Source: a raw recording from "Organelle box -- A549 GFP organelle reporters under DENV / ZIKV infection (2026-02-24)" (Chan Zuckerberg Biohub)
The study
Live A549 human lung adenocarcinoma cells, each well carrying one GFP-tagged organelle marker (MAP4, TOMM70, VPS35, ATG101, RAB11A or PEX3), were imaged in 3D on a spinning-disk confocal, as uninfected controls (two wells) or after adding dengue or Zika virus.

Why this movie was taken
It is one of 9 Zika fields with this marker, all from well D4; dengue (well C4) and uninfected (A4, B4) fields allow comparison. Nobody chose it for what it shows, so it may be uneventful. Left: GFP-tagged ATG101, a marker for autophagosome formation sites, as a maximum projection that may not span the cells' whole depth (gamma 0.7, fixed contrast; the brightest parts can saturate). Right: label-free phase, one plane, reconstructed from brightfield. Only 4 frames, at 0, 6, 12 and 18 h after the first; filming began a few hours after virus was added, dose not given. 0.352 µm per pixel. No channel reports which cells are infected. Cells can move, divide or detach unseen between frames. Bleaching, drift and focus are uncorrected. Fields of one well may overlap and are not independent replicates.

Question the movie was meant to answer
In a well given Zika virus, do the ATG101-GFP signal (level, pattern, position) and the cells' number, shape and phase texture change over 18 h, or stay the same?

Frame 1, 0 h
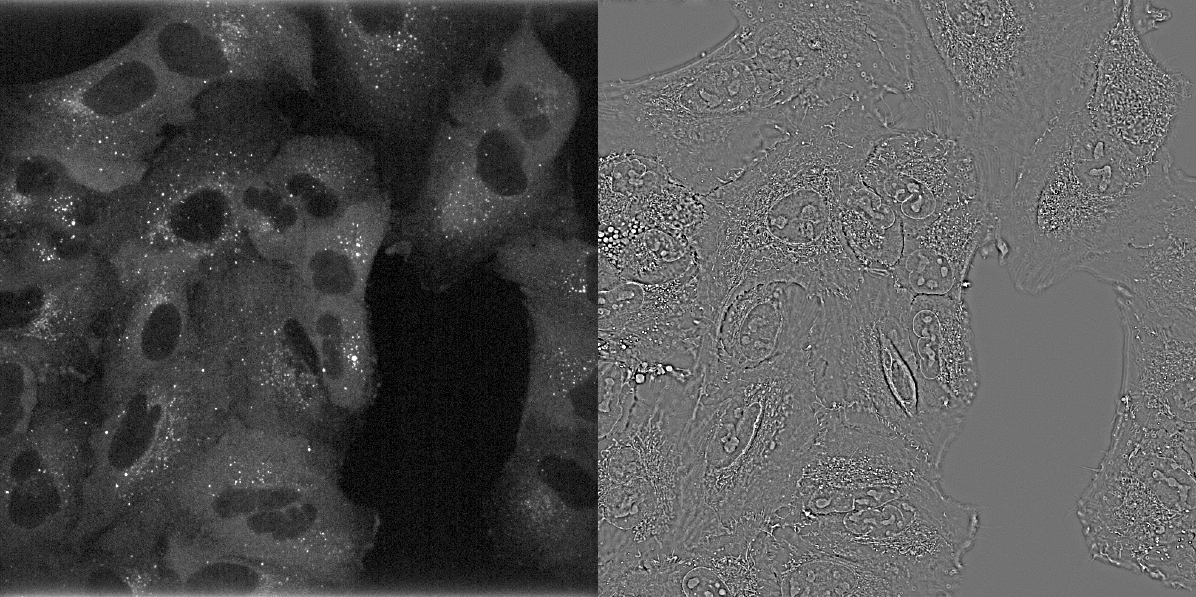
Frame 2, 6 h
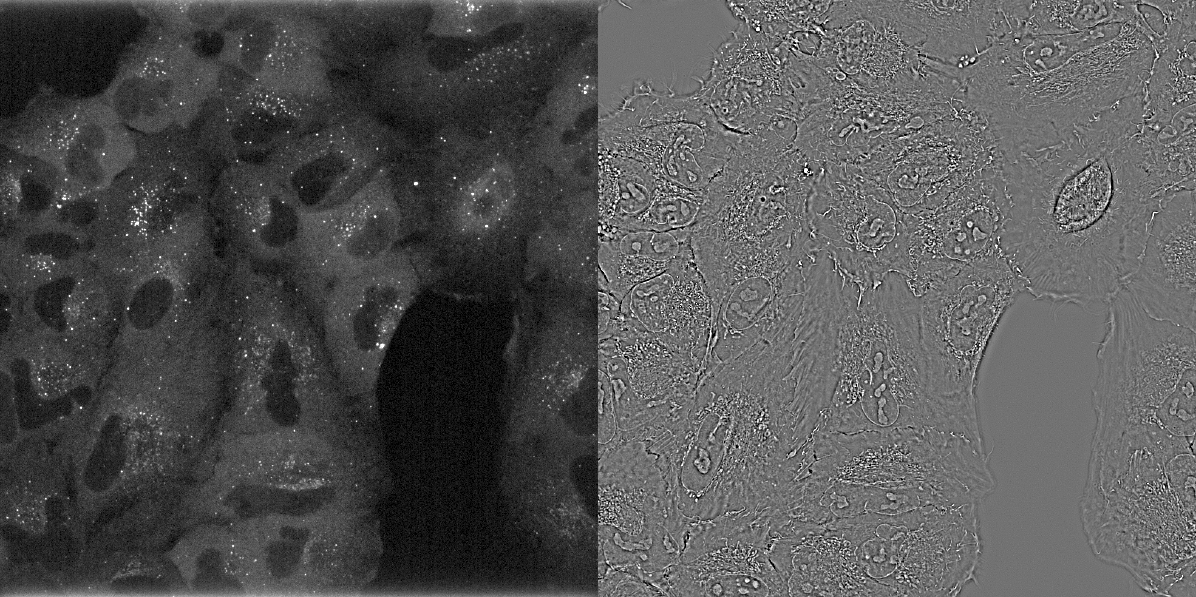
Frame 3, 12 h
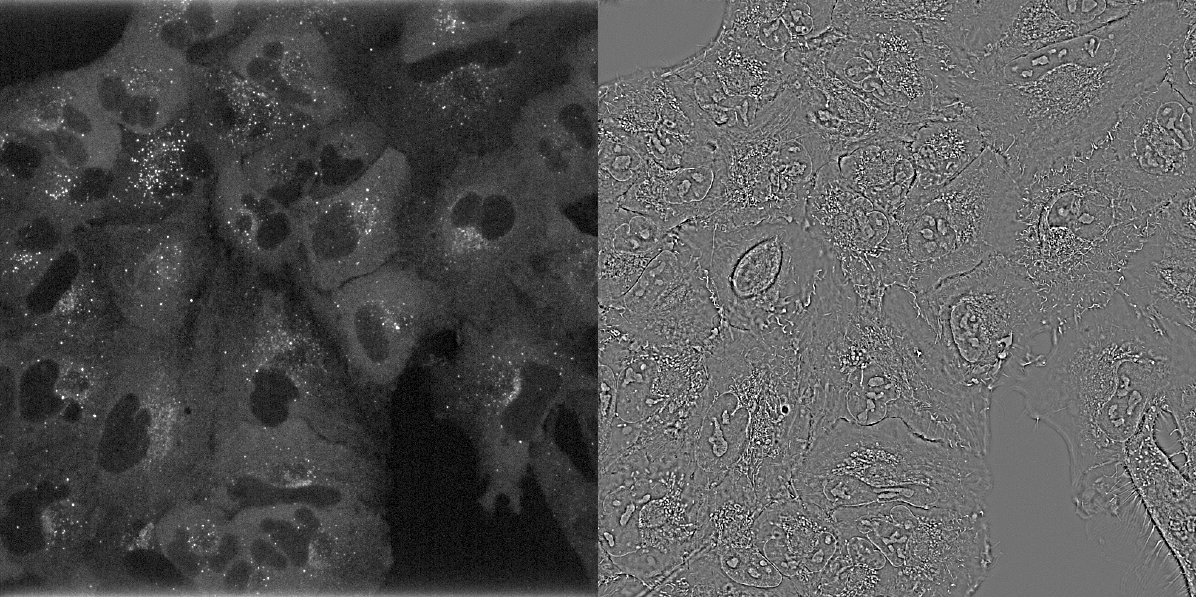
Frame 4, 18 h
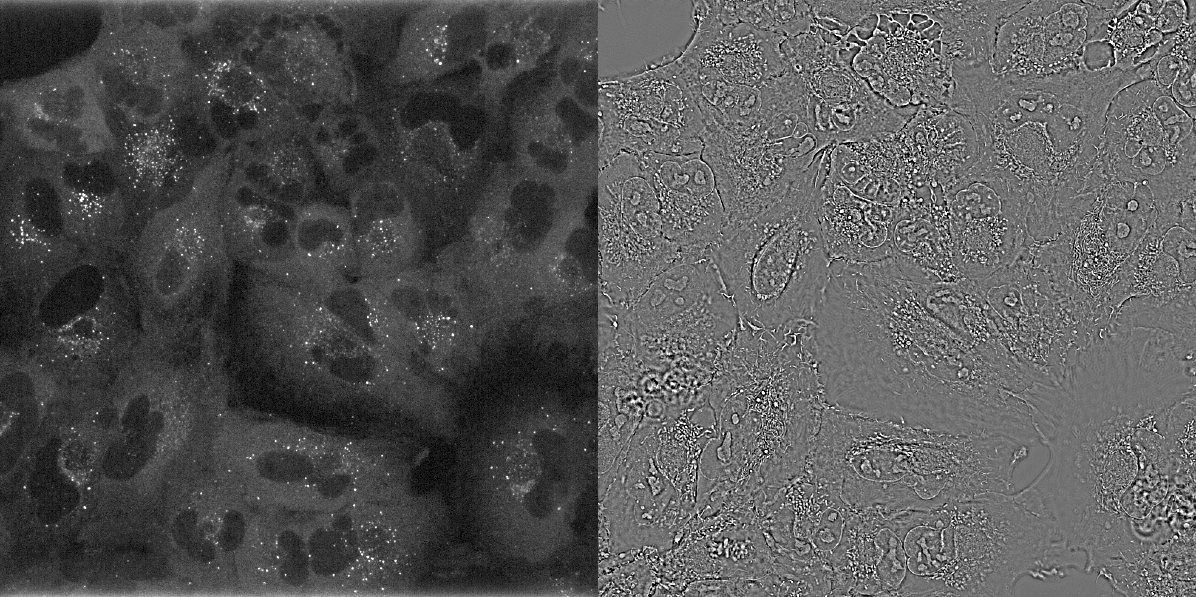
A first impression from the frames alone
Smooth zone enclosed by a U-shaped nucleus, with ATG101 puncta and granules at its rim. Seen: a smaller smooth zone beside a straighter nucleus at 12 h, then at 18 h a larger rounded zone with the nucleus wrapped around it and coarse granules and puncta at its edge. Diffuse ATG101 remains inside, so it is not an empty vacuole. Known: Zika gathers remodelled ER into perinuclear compartments, which can indent the nucleus. Inference: a growing viral compartment or an aggresome-like cluster may exclude autophagy initiation sites from its core and leave them at its border. An enlarged Golgi or centrosome region is the main alternative, and the identity of the cell across 6 h is only probable.

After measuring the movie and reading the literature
ATG101 dots border a zone beside bent nuclei
In one Zika-treated well, dots of an early autophagy protein bordered a rounded zone beside the nucleus in 8 of about 94 cells at 18 h and in none of about 111 in one dengue and two uninfected fields; the zone is probably the virus's known replication compartment, but no viral marker was imaged.

What cannot be tested comes first: no channel shows virus, ER, Golgi or centrosome, and there is one Zika well. Viral identity is therefore inferred.

The first reader's observation is real. At 18 h one cell near the top carries a rounded zone, about 13 by 15 µm, in the hollow of a concave nucleus. Coarse phase granules and ATG101 puncta border it: 3 puncta in the core against 20 in the rim, with core GFP well above nuclear level, so it is not a hole. At 12 h a smaller zone lies by a straighter nucleus in probably the same cell; scored in shuffled tiles it was only a weak case then.

It repeats in the same well. Scored before decoding, definite puncta-rimmed zones numbered 0, 1, 2 and 8 at 0, 6, 12 and 18 h in three Zika fields, the last among about 94 segmented nuclei. One dengue and two uninfected fields gave none, about 111 nuclei at 18 h. Four weak cases came from uninfected fields and one from dengue. The 6 and 18 h pass was only partly blind, and no automated ring measure separated conditions; two were unfit and one was never validated.

Measurements narrow the reading. Over all 11 sightings, puncta density was 9.6 (core), 15.5 (rim) and 7.8 (farther out) per 1000 px: a crowded border, not a core emptier than distant cytoplasm. The phase core was clearly smoother than its rim in only 6 of 11. Concave nuclei were frequent everywhere, 66% in Zika and 54% in the other fields at 18 h, so bending alone is not a sign of infection.

The best explanation is the known Zika compartment. In SNB19 cells Zika gathers the ER into one body beside a bean-like nucleus within 24 h, while dengue takes about 48 h. In A549 cells Zika vesicles collect at the microtubule-organizing centre in a vimentin cage. Reported areas of 50-300 µm2 include the target's roughly 160. The reader's viral compartment and aggresome-like cluster may be one structure, and Golgi is expected in and around it.

A maximum projection could place puncta on a rim they do not touch. The target survives this because single-plane phase shows the same zone; zones without a smooth phase core may not.

The compartment and the bent nucleus are in print (PMC8699624). ATG101 puncta at its border were not found in my searches. Recruitment, displacement and trapping at a cage are all untested; in the target cell the phase granules share the rim, which favours plain displacement (inference). Staining for NS3 or dsRNA with ATG101-GFP in z-stacks, across several wells, would decide.

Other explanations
1. Ordinary or enlarged Golgi/centrosome region, about 12%. For: ATG101 clusters lie beside the nucleus in controls too, concave nuclei are common there (54% at 18 h), and four weak calls came from uninfected fields. GM130 lies at the core of and around the Zika viroplasm, so the places may coincide. Against: 0 definite zones in about 251 uninfected nuclear segments over four times.
2. Aggresome or stress body without viral replication, about 5%. A549 cells form aggresomes under Zika, but there the body contains the replication vesicles.
3. Well, crowding or scoring effect, about 8%. For: one Zika well; the 6 and 18 h pass was only partly blind; automated measures did not separate conditions. Against: 0 definite at 0 h in the same fields; the 12 h pass was blind except for the main movie and found 2 definite in Zika, 0 elsewhere.
4. Projection: a maximum projection can place dots from other heights on a rim, and dots above or below can fall on the core. Unlikely to create the target, where one-plane phase shows the same zone; possible for the zones without a smooth phase core.

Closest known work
Nearest: PMC8699624 (opened by find-passages). Same: Zika compartment, toroidal or spherical, beside a bean-shaped nucleus by 24 h (text citing Fig. 1a-e,h and Movie S1); dengue about 48 h. Differs: SNB19 cells, immunostaining, no autophagy-initiation marker in the passages read.
PMC13288479 (opened by find-passages). Same: A549; Zika vesicle clusters at the microtubule-organizing centre, vimentin cage by 30 h. Differs: fixed cells; mitochondria colocalise with clusters (West Nile virus); a text search for autophagy and ULK returned only a reference title.
PMC10754076 (opened by find-passages). Live ER clustering into perinuclear Zika compartments of 50-300 µm2; no ATG101.
PMC13517270 (opened by find-passages). NS3 alone builds a similar compartment; no ATG101 in passages read.
PMC5977252 (abstract only). Zika raises LC3 dots in endothelial cells; no position given.
Left as new: only the position of ATG101 puncta around the zone.

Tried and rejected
Phase smooth-core detector: about 100 hits per frame in every condition and missed the target; invalid. Enclosure detector on puncta: no difference between conditions, never shown to find the known rings, so neither support nor a valid negative. Cluster hollowness: centred on density peaks, so cannot register rings; no difference between conditions. Radial GFP profiles: rise of more than 5 grey levels from core to rim in 7 of 9 zones (my earlier 'eight' was a miscount); selected by eye, neighbouring nuclei distort them. Nuclear growth from 12 to 18 h: rejected, the 12 h mask was incomplete. Nuclear bending as a Zika-specific sign: weak, 66% vs 54% concave at 18 h.

